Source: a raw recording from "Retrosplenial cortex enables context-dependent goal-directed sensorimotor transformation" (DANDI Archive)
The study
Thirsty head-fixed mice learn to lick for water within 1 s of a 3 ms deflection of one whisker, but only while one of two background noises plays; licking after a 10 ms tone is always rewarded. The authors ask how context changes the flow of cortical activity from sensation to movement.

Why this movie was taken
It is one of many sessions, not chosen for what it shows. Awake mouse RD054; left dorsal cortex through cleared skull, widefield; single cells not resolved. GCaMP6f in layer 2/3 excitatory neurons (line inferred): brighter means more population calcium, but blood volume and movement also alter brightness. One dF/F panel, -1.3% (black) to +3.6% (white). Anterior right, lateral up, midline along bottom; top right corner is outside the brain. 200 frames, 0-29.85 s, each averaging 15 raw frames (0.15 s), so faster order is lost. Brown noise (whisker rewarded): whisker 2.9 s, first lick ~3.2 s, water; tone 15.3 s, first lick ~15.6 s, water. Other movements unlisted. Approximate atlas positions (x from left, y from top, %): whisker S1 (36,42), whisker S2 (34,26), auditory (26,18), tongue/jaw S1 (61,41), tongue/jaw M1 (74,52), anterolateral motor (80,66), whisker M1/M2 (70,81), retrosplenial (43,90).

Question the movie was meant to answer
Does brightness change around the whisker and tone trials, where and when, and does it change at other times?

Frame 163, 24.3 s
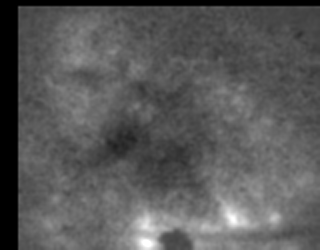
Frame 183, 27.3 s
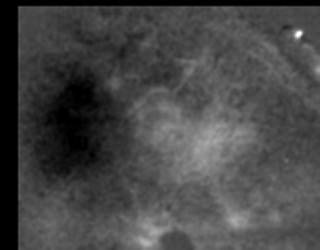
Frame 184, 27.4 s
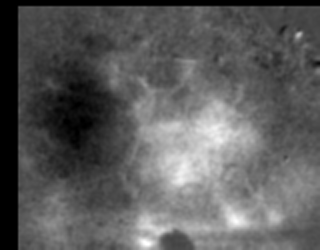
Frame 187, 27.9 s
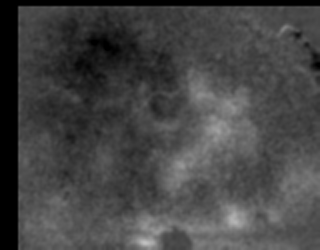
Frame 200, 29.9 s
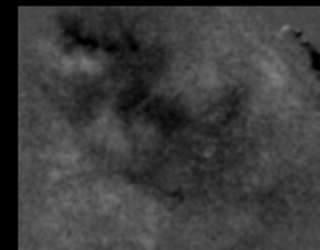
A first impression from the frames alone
The two-focus pattern of both rewarded licks recurs with no stimulus or rewarded lick. Seen: two soft foci near the same positions dominate at 3.3 s, 15.6-15.8 s (from the notes) and 27.4 s. They do not dominate the tongue/jaw flash at 25.8 s. Known: forelimb cortex responds to paw movement and its sensory feedback. Inference: much of the strongest apparent lick-related activity in this mouse may report a stereotyped paw or bracing movement that usually accompanies licking. This matters for reading a sensation-to-licking sequence from widefield maps.

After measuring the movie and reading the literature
Two lick-time cortical bright spots also appear alone
Once in one recording, two bright spots that flare over a mouse's touch and movement cortex when it licks after a whisker touch flared again with no listed cue or reward; the mouse may have moved its body or made an unlisted lick, and the recording cannot say which.

First, what is missing: no paw video, continuous lick trace or touch map is available, so the cause cannot be tested. The event is one of one, in one mouse.

When this mouse licks after a whisker touch, two patches of left sensorimotor cortex dominate. The anterior one (F1) lies between the tongue/jaw sensory and motor sites; the medial one (F2) lies well away from both. At 27.45 s, with no listed stimulus or reward, the same two patches are the strongest local peaks, each about 2.6-2.7% up, with a dip between them. With positions fixed from another clip of the same mouse, only three events in 30 s cross 2.5 SD jointly: the whisker lick (4.85), the tone lick (2.50, one frame) and 27.45 s (4.52). Peaks match that clip's lick within 0.2 mm (chance p = 0.0007). At 25.8 s tongue/jaw S1 and ALM flash without the foci.

The claim that the pair marks both rewarded licks is too strong: the tone lick fails the position test, and its foci are on average explained by the broad tongue/jaw rise. Nor is 27.45 s a replay of licking: map correlation with the licks is 0.23-0.36 against 0.73 between licks, and ALM, whisker motor and retrosplenial signals are about 26-29% of lick size.

An artefact is unlikely given fast timing, round shape and different GFP signals, but 15-frame averaging could merge successive foci into one pair.

The paw reading is uncertain. For it, F2 is 0.53 mm from forepaw S1 placed by the paper's offset, almost 2 mm from tongue/jaw sites, and 2.3 SD above what tongue/jaw and ALM signals predict. Against it, F1 is nearest to tongue/jaw cortex and 89% predicted by those signals; tongue/jaw S1 reaches full lick size at 27.45 s; and edge flicker, the only movement sign, accompanies the pair in just 1 of 5 bouts outside listed licks. An unlisted lick, the first reader's own refutation, remains possible (about 35%). A movement with some body part is slightly favoured (about 50%).

The source passages I read report jaw, whisker and pupil tracking and do not describe this. Body-movement signals in widefield licking tasks are already known with hindlimb video (PMC7332290). What is left is one tidy instance of a known concern.

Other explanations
1. An unlisted spontaneous lick or jaw movement without a limb part (about 35%). For: only first licks of trials are listed and 'other movements are not listed'; tongue/jaw S1 and M1 rise; F1 borders orofacial cortex and follows it. Against: ALM is weak (+0.46), F2 is far from tongue/jaw sites and exceeds its prediction; 25.8 s shows the opposite combination. A brief unrewarded lick may differ from rewarded bouts, so not excluded.
2. Spontaneous cortical event without movement (about 10%). Against: edge flicker in the same frames, though that is nonspecific.
3. Haemodynamic, motion or processing artefact (about 5%). For: no haemodynamic or motion correction; a large dark patch covers whisker S1 just before. Against: rise within two 0.15 s frames, decay in about 0.6 s, round rather than vessel-shaped foci; GFP mice differ. Processing: the 25th-percentile subtraction is a fixed offset per pixel and cannot make a brief change; 0.8 px smoothing is far smaller than the foci. Averaging 15 raw frames could merge foci that fired in succession into one apparent pair; clipping flattens lick peaks; the 30 s excerpt hides how often this happens. Projection/tilt limits area naming.

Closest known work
Nearest: PMC7332290 (opened, passages): head-fixed mice licking on cue under widefield GCaMP with tongue, whisker and hindlimb video; hindlimb-area and ALM signals covary with body movement and licking, and excluding trials with hindlimb movement removes part of the pre-trial activity. Same principle with behaviour measured. Left as new: only that one mouse's two-focus whisker-lick shape recurred once without a listed trial.
PMC10986998 (opened, passages): forelimb and hindlimb S1 are most informative for classifying locomotion versus rest. PMC10097678 (opened, passages): widefield maps of passive forelimb displacement over forelimb S1 and M1. PMC8186564 (opened, passages): widespread action-related signals at choice execution. PMC8285666 (opened, passages): widefield whisker-to-lick task, says body movement needs careful consideration. PMC6859494 (abstract only): tongue-jaw M1 in a whisker-to-lick task. Musall et al. 2019 is cited by the source but the search did not find it.

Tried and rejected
Exact replay of the lick map: rejected (0.23-0.36). Edge or vessel motion artefact: judged unlikely on shape, timing and GFP. Repeated frames: none in the main movie. Misregistration within RD054: vessel maps of the two clips align within 0.4 px; other mice did not register, so cross-mouse positions rest on the given atlas positions. Tone lick as a clean second example: failed (0 frames). Edge flicker as a marker of the event: failed (1 of 5). The 9.6 s event in rec_16214782 as a clean repeat: failed on peak positions. The first joint ranking was partly circular and was replaced by a check.

